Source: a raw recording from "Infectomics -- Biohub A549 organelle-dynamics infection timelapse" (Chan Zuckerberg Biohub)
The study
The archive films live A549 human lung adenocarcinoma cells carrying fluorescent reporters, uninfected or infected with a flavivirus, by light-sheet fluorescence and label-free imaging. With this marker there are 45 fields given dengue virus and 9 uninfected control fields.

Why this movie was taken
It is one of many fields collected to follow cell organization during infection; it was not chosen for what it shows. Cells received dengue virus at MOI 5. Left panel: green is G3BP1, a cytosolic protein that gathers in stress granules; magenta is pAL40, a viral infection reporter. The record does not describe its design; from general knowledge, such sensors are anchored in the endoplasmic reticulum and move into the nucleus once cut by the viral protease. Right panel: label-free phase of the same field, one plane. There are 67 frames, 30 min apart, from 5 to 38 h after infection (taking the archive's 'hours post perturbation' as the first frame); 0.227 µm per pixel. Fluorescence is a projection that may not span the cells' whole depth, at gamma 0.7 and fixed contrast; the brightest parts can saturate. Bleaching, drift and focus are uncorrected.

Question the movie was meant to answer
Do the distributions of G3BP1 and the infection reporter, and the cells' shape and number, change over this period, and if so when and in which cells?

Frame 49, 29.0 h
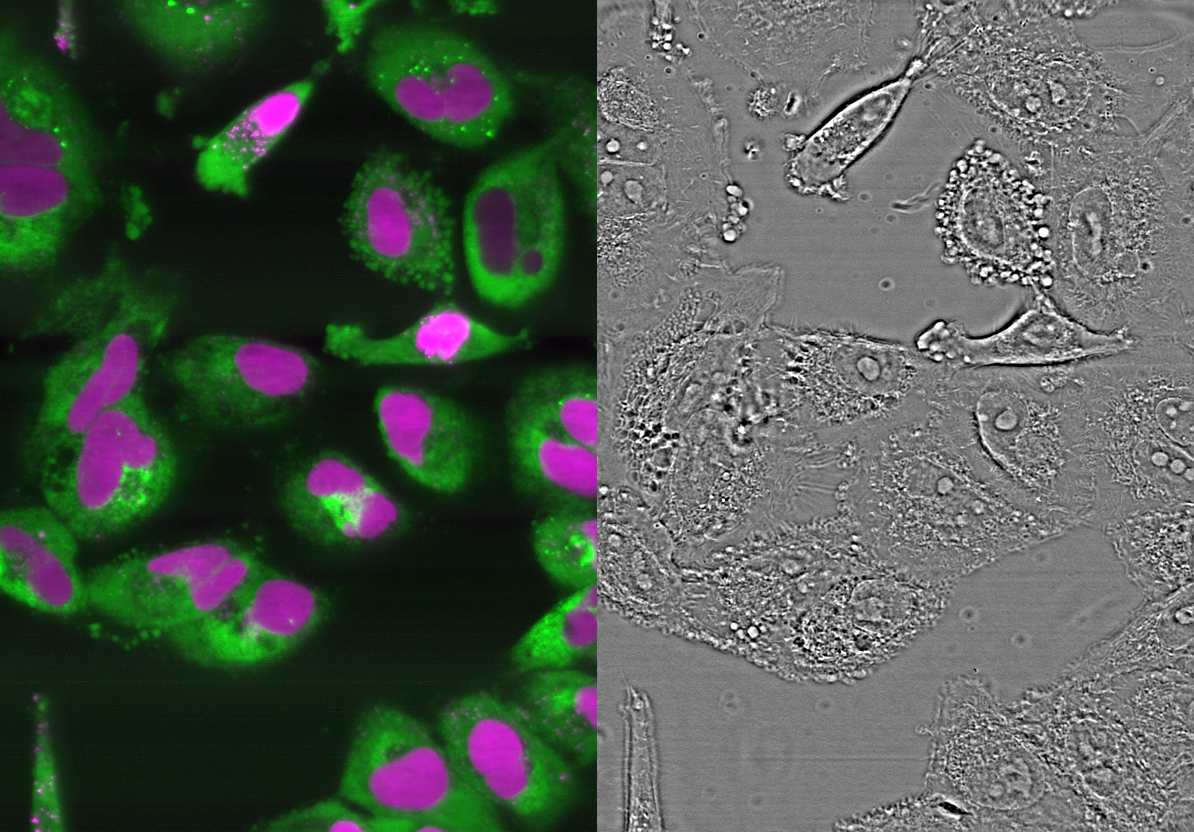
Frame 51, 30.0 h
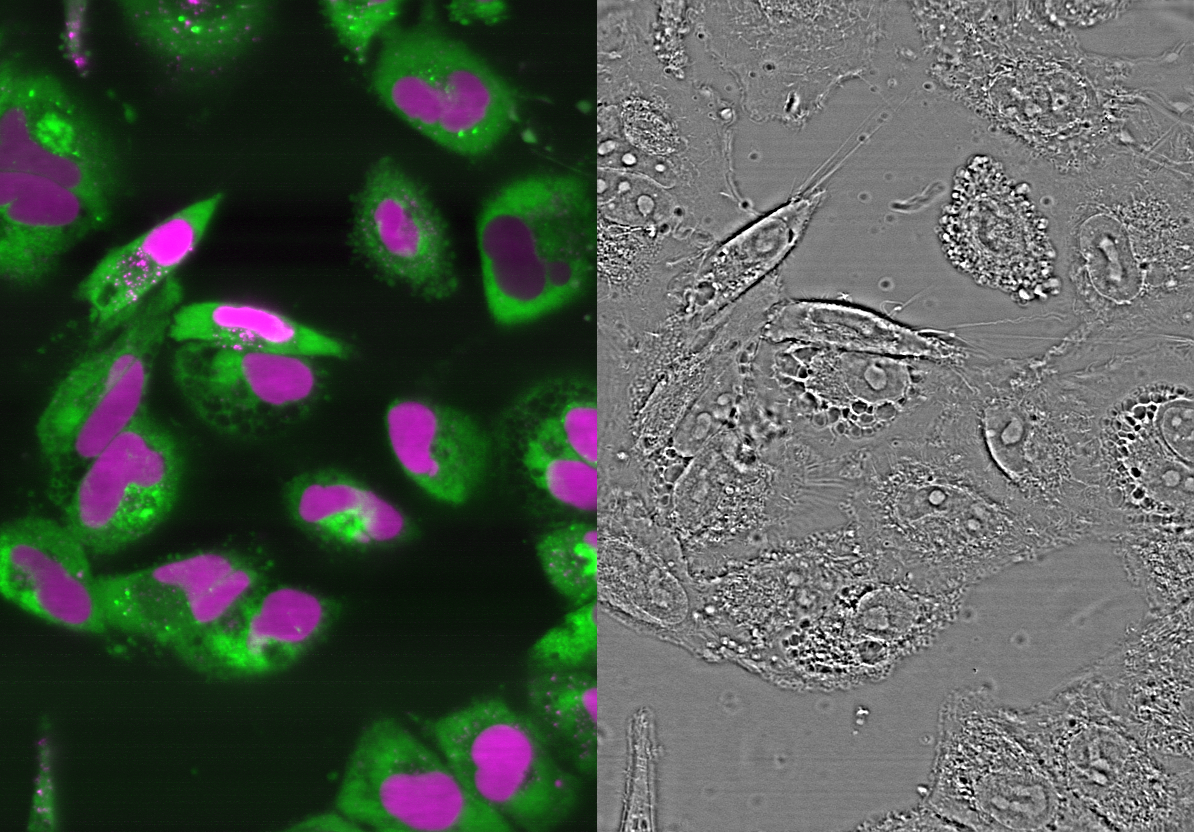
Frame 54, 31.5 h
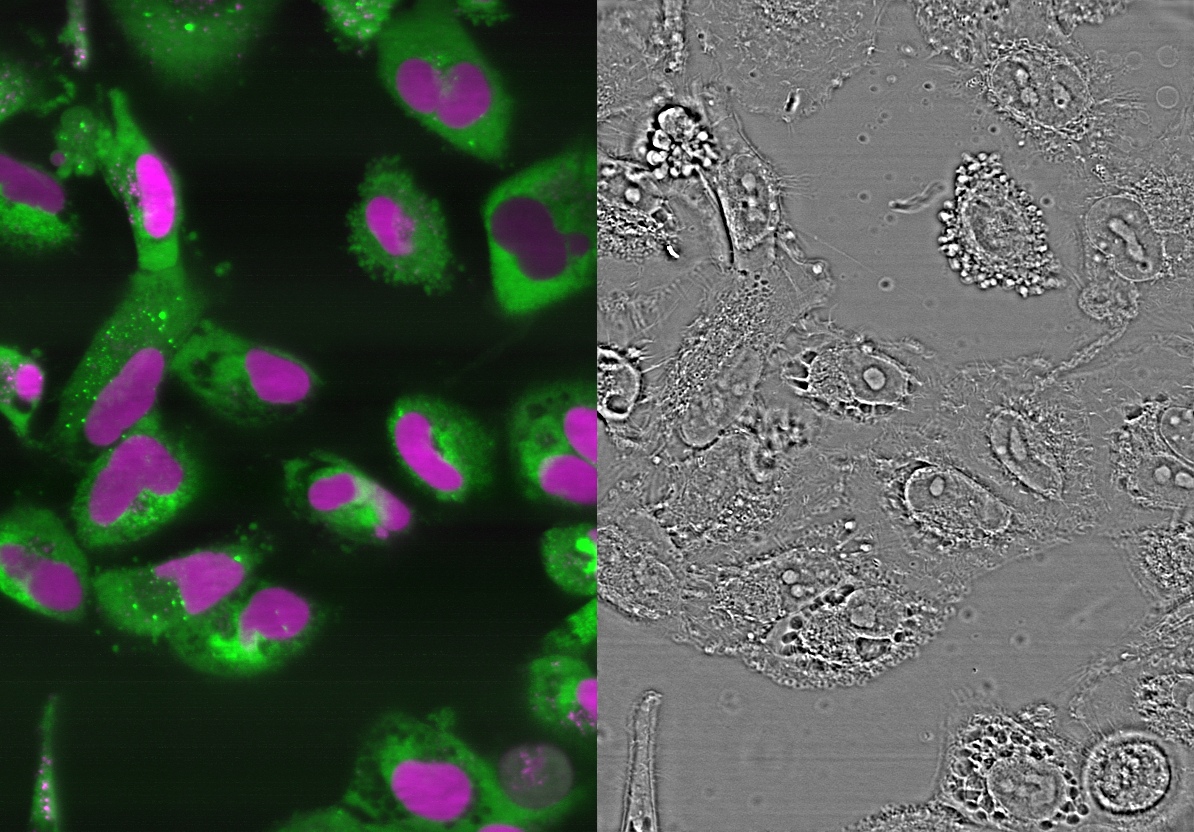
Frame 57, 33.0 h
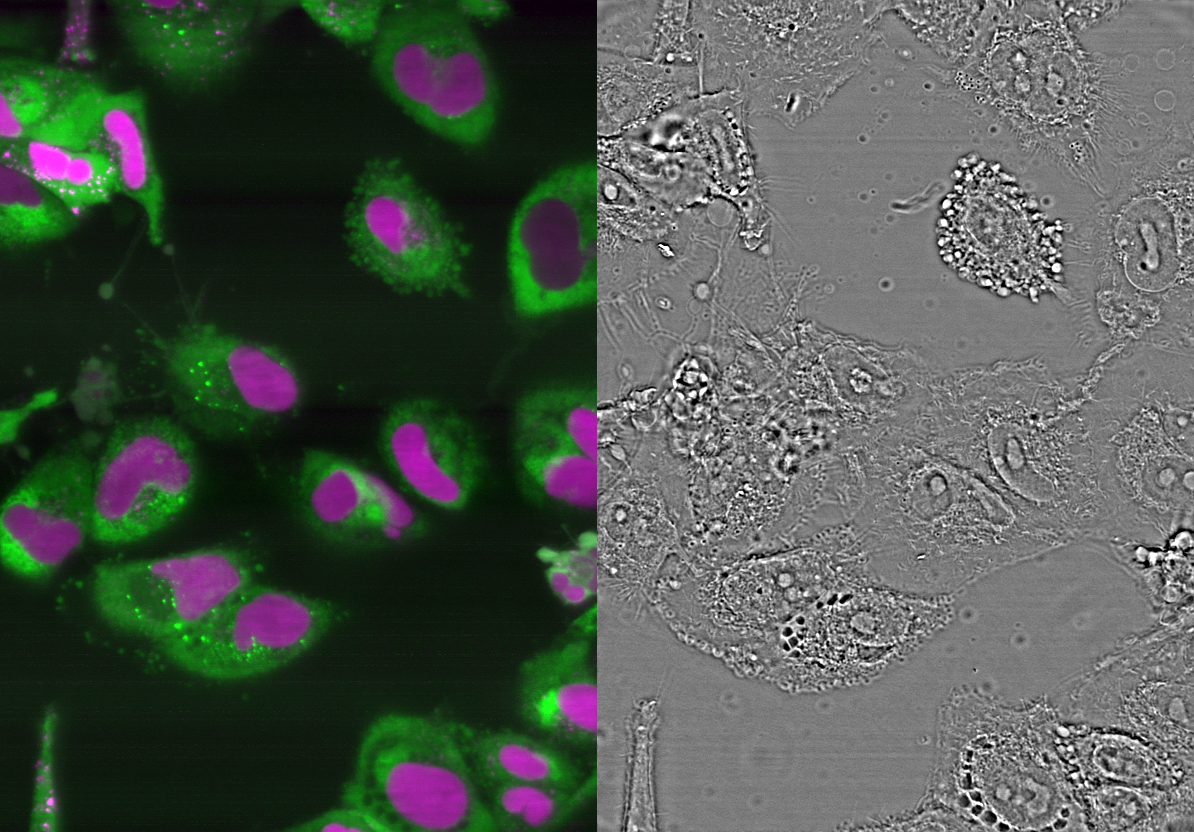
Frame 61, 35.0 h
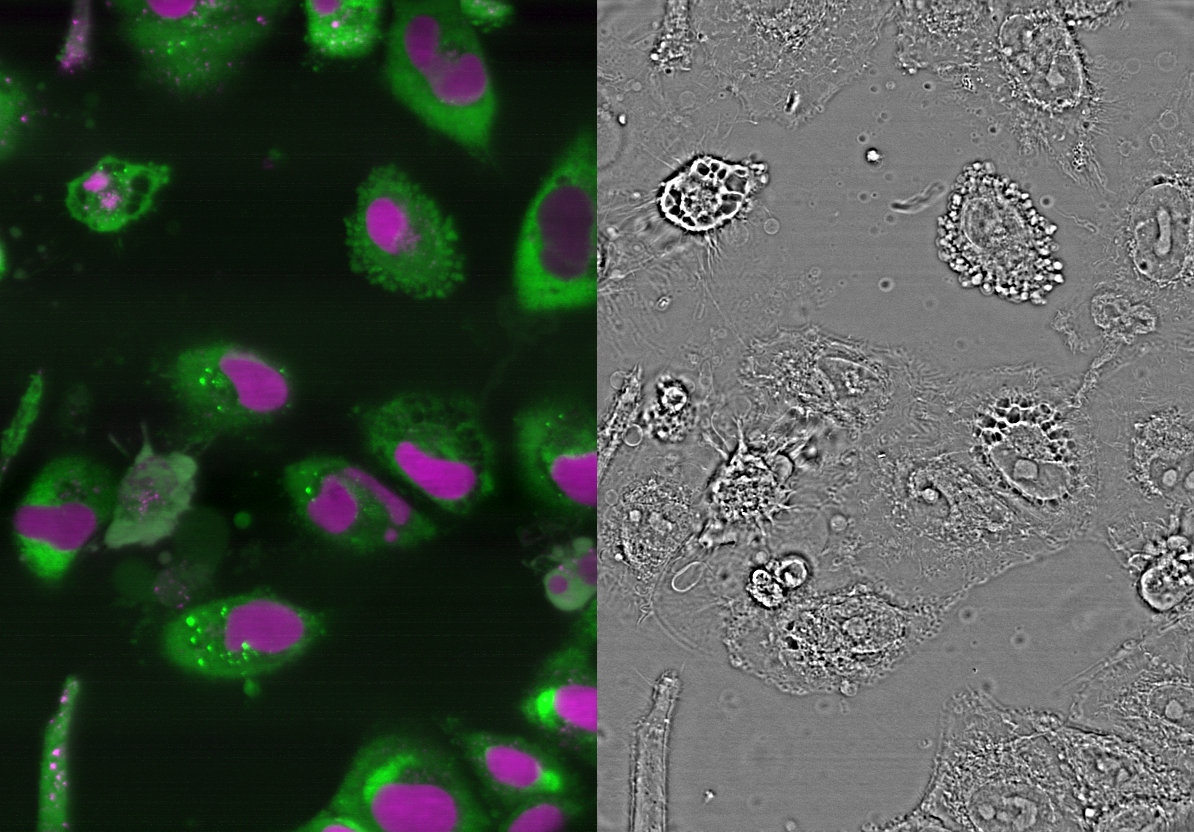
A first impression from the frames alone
Vacuoles disappear just before or as scattered G3BP1 foci appear, cell after cell. The notes treat vacuolation and G3BP1 condensation as separate events, but several cells seem to run them in order. The leftmost bridge cell is full of clear compartments at 29.5-31.5 h, has lost most by 32.0 h and shows crisp scattered foci by 33.0 h. The left cluster's upper survivor has G3BP1-free holes and streaks at 28.5-30 h, then many fine foci at 31.0-31.5 h. The lower-edge cell's vacuoles shrink as its perinuclear mass becomes scattered foci at 33-34 h, and the lower-right cell clears vacuoles as G3BP1 gathers beside its nucleus. My guess is a staged response: ER or macropinosome swelling, then recovery with translational stalling (for example through PERK). Alternatively, water leaving the vacuoles could alter cytoplasmic crowding and so condensation. The middle bridge cell is an exception, with foci at 16 h and vacuoles at 35 h but no obvious foci afterwards.

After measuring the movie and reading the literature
Stress-protein dots often follow vacuole loss, but loosely
In four films of dengue-infected lung cells, 12 of 17 cells that filled with clear bubbles and then lost them showed bright dots of the stress protein G3BP1 between half an hour before and two and a half hours after the loss, but four never did, and dots also appeared in many cells with no such episode.

The tests are weak, so that comes first. The first comparison of vacuole loss with G3BP1 foci found nothing. A later one did, but with a detector changed after that null, a window set after looking, and three cells added late. The association is exploratory.

What is seen is still clear in single cells. In dengue-treated A549 cells the cytoplasm fills with round compartments that are dark in phase and exclude G3BP1. Most last about 1.5 to 5 hours and then vanish; one lasted over six. Several cells live on to the end of the film, while others later round up or die, including track 8, the left cluster's upper cell and the large B3 cell. One uninfected field showed no clustered vacuoles; eight others were not opened.

The first reader proposed that vacuole loss comes just before, or with, scattered foci. Of 17 cells followed long enough in four movies, 12 gained foci from one frame before to five frames after loss, one was weak and four gained none. The leftmost bridge cell is the best example: vacuolated to frame 54, clear at 55, dotted at 56. A large B3 cell clears by 56 and by 58 its perinuclear G3BP1 has broken into dots. The split is uneven: 5 of 6 in B3 and 4 of 5 in the main movie, but 2 of 5 in B2 and 1 of 1 in A3.

Strict order fails. The lower-edge cell condenses G3BP1 with vacuoles still present, the left cluster's upper cell overlaps the two, and two further cells show foci during vacuolation. The lower-right cell makes mainly a perinuclear patch.

In the exploratory test 10 of 18 events had a foci jump near loss against 5.4 expected from same-frame cells (p=0.011), or 7 of 15 without the late additions, not re-tested. Jumps also fell while vacuoles were present in 6 of 18, and in 32 of 55 tracks with no scored episode. The mean rise is clear only 1.5 h after loss.

Phase is one plane and fluorescence a possibly partial projection at 30 min steps, so focus could shift a lag by a frame or hide foci. It is unlikely to create the vacuoles, which appear in both channels, with nucleoli staying sharp through loss.

Mechanism is untested. No paper comes with the data. The nearest opened work reports stress granule suppression by dengue and vacuolation with Zika; neither passage times one against the other. Blind scoring of all fields would decide whether the link is real.

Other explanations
1) Coincidence of two common late events, helped by unblinded choice of cells, detector and window. For: null first test; 32/55 non-event tracks also jump. Against: exploratory excess over same-frame cells, and abrupt onset within a frame of loss in 24, 79, 146, 162 and 83. About 38%.
2) Water from vacuoles changes crowding and condensation. For: short lags in some cells. Against: full collapse without foci in 57, 157 and 161; lags to 2.5 h; foci with vacuoles still present in 11 and 80. Water returned to the cytosol would dilute it (inference). About 5%.
3) The reader's staged swelling, then recovery with PERK-type translational stalling. A specific form of the best explanation; untested, and the strict order is contradicted by 11, 80 and 164. About 7%, counted apart from the 45%.
4) Imaging or detection: vacuole walls, focus or projection hide or mimic foci. For: walls count as spots; phase is one plane and fluorescence a possibly partial projection. Against: foci are visible among vacuoles in 11, 80 and 164, nucleoli stay sharp in phase across loss, and G3BP1-free holes vanish as well as phase blobs. About 5%.

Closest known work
Nearest opened papers:
- PMC5225315 (opened, passages): dengue and Zika repress host translation and suppress stress granules and eIF2alpha phosphorylation. Same virus and granules; no vacuoles in the passages read. It speaks against assuming that these foci are an ordinary stress-granule response.
- PMC7508361 (opened, passages): Zika in muscle cells causes strong vacuolization, described as paraptosis-like; cites Monel 2017 (not opened). Same kind of vacuolation, treated as cytopathic; no stress granules in the passages read.
Left as new: reversal of vacuoles in living dengue-infected cells and its loose timing to G3BP1 foci.

Seen only as search openings: PMC2045667 (dengue in A549 activates the unfolded protein response with translation attenuation), PMC6613768 (Zika redistributes stress granule proteins), PMC7948973 (hyperosmotic condensation). Oscillating stress granules in hepatitis C infection are recalled from memory; checks did not return that paper.

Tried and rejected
- First detector counted vacuole walls as spots and gave a null. Replaced by a roundness filter; this change after a null is a researcher choice.
- The vacuole score also picks up blebbing rounded cells (2, 33, 89, 119, 125) and a dividing cell (21), removed by eye. Early non-zero cluster counts in the main and A2 movies include such blebs, so field totals are not clean vacuole counts.
- Foci per cell rise late in most dengue movies but say nothing about order.
- Not run, no calls left: blind re-scoring, a re-test without the three added tracks, G3BP1 foci in controls, the other control fields, and a last literature search on reversible vacuoles with granules (refused).

